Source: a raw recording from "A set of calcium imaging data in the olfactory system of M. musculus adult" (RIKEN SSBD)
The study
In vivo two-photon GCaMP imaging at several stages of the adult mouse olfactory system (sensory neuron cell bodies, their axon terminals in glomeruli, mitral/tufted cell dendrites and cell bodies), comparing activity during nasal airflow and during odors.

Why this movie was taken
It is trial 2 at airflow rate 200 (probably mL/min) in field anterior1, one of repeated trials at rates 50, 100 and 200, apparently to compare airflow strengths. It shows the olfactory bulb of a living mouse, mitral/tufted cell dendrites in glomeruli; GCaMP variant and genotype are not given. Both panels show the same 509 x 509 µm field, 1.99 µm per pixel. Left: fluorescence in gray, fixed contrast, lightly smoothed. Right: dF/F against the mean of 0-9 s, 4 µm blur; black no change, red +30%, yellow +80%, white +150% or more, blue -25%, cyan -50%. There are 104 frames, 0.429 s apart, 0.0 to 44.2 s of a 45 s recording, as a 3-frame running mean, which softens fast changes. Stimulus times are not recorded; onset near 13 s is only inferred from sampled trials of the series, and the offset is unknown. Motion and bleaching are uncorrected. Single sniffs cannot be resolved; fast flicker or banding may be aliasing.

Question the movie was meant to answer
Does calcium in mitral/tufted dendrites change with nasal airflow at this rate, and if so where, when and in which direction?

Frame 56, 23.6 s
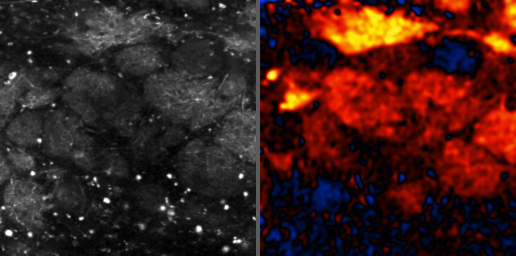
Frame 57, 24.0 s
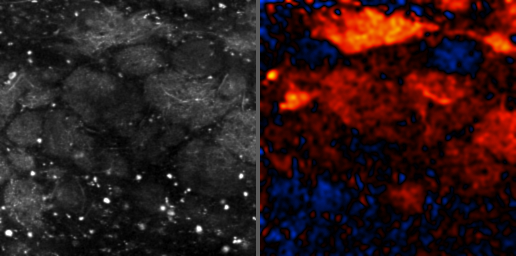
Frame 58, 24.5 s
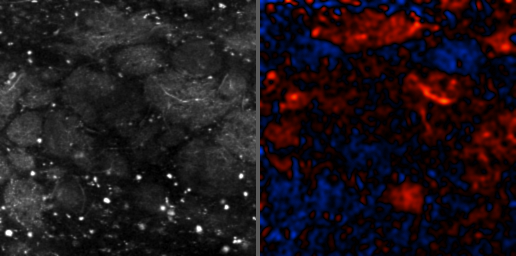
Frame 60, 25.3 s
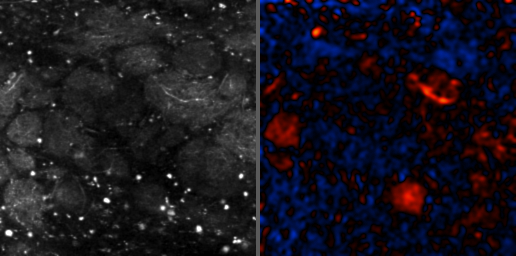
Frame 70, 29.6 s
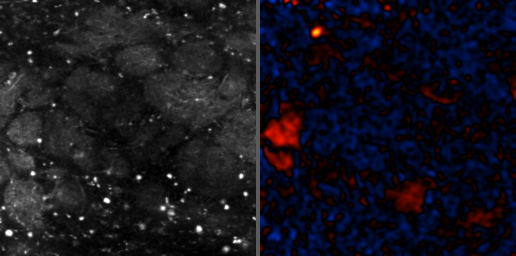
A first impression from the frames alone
One curved dendrite-like process keeps its calcium for seconds after its glomerulus returns to rest. As surrounding neuropil collapses at 24.0-25.3 s, the process remains near 40% and then fades over roughly 6 s, with a faint trace at 31.3 s. The far-edge territory loses almost all its signal within about 1.5 s in the same movie, so slow sensor decay alone does not readily explain the contrast. Its resting fluorescence shows no equally clear line before airflow. Inference: continued firing, a plateau potential or slow calcium clearance in one cell, possibly a tufted or juxtaglomerular cell whose activity outlasts its glomerular input.

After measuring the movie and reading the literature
One dendrite brightens as its glomerulus goes quiet
In the mouse olfactory bulb, one thin nerve-cell branch brightened again just as the cluster around it went quiet at the apparent end of an airflow pulse and glowed for several seconds, in all three trials that had this branch in view at the same airflow.

What cannot be tested comes first. There is no stimulus or breathing trace and no volume stack, so airflow offset, cell type and mechanism are inferences.

As the large central glomerulus falls quiet near 23-24 s, one curved, branched process stands out. The first reader saw lingering calcium. The process actually re-brightens: in trial 2 the raw line goes from 0.257 at 23.2 s to 0.333 at 26.2 s, twice its resting 0.165, while the flank falls. It halves in about 2 s and is nearly gone by 32 s. Trough-to-peak rises occur in 3 of 3 rate-200 trials with this plane in view, with traces correlated at 0.90-0.94. Tufts of the same glomerulus that were brighter at 21.9 s were almost at rest by 24.5 s in trial 2. Passive slow decay does not explain this.

The size of the rise needs care. The same mask moved across the field never matches it in trials 2 and 3, but 6 of 2,800 positions do in trial 1. Without neuropil subtraction, the late mean exceeds the airflow mean in 2 of 3 trials, not in trial 1. Subtracting a quarter of the flank makes it 3 of 3 with that mask, but the true share is unknown, and masks drawn on other trials give weaker rises. The middle of the process in trial 1 does not rise above its airflow level. So re-brightening is seen; a response larger than that during airflow is likely but not shown.

Focus is unlikely: shifts stay near 0.3 px and puncta hold steady. Running means and slow scanning blur timing and may alias breathing, but do not draw a curved line for seconds. Trial 4, at another depth, shows a different segment rising at the same time. At rates 100 and 50 no clear late rise was seen, in other planes; a few remnant pixels are active earlier, which weakens a strict link to airflow offset. Other places in the field also rise late.

The best reading is an OFF or rebound rise, about even odds. Its main rival is rhythmic firing that simply continues, with the trough as one gap; a breathing change comes next.

Whether the source paper shows this is unknown, since it could not be read. The nearest opened paper, PMC13066794, reports seconds-long OFF signals in mitral/tufted glomeruli after odor; PMC3578271 shows single-cell OFF responses. What remains as new is narrow: one process, one glomerulus, one field, with airflow. A stack, varied pulse lengths and a breathing record would decide.

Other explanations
1. Continued rhythmic firing at the airflow level, with the 23 s trough as one gap between bursts (close to the first reader's 'continued firing'): about 0.25. For: bumps during airflow reach nearly the late level (raw line about 0.31-0.32 at 19-22 s, 0.333 late); trial 1 late mean is below its airflow mean. Against: the late maximum follows the neuropil fall in 3 of 3 trials; any substantial neuropil share makes the late signal higher.
2. Breathing or sniff burst after airflow, driving this cell: about 0.12. For: slow bumps; offset sniff bursts in awake mice (PMC3610170). Against: neighbouring tufts do not respond. Untestable here.
3. Passive slow clearance or slow sensor alone: about 0.05. Cannot give a re-brightening; may shape the fade.
4. Focus shift: about 0.04. Against: checks.
5. Unmasking only, steady line while neuropil dims: about 0.04. It does explain invisibility earlier, but not the raw trough-to-peak rise.

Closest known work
Nearest: PMC13066794 (passages opened): two-photon GCaMP6f in mouse mitral/tufted dendrites; odor offset activates glomeruli distinct from and anticorrelated with ON glomeruli, for seconds; release from inhibition discussed. Same: tissue, timing, persistence. Differs: odor and glomerular averages. Left as new: one process within an ON glomerulus, with nasal airflow.
PMC3578271 (passages opened): juxtaglomerular cell bodies with OFF calcium responses that track odor offset; rebound spiking in 4 of 7 inhibited cells. Differs: cell bodies, odor, synthetic dye.
PMC6397952 (passages opened): some mitral/tufted cells signal odor concentration decrements. Differs: odor steps, no airflow change.
PMC3610170 (passages opened): sniff bursts at odor offset can give apparent responses.
PMC5890244 (passages opened): sister mitral/tufted cells respond diversely; no offset result in passages read.
PMC13116878 (passages opened): airflow affects glomerular activity; no offset rise in passages read.
PMC4684409 (abstract only): persistent firing from slow sodium removal, accessory bulb.

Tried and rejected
Rejected as sufficient: focus or motion, pure unmasking, passive slow decay.
Went against the reading: trial 1 moved-mask and raw-level results and the cross-trial masks; late rises elsewhere (dark glomerulus near (147,198) covaries late with the line, r 0.87-0.91; left glomerulus near (20,132) and spot near (57,32) rise late), so late activity is not unique to this process. The rise is not uniform along it: the middle third in trial 1 ends lower late than in airflow (0.114 against 0.147), and a box on the left part barely changes in trial 2 (0.061 to about 0.067). A far-left piece near (152,75) covaries in the fade but does not rise from the trough. The faint thread near (168,120) does not follow the line (r 0.20-0.56), so no cell body was found. A check failed on a mask-size error and was rerun as a check.
Processing: the movie is smoothed, a 3-frame running mean, one optical plane at 2.3 Hz. Averaging shifts times by about 0.4 s and cannot create seconds of signal in one curved line. Slow scanning can alias breathing into the bumps. dF/F was not used for the rise test.

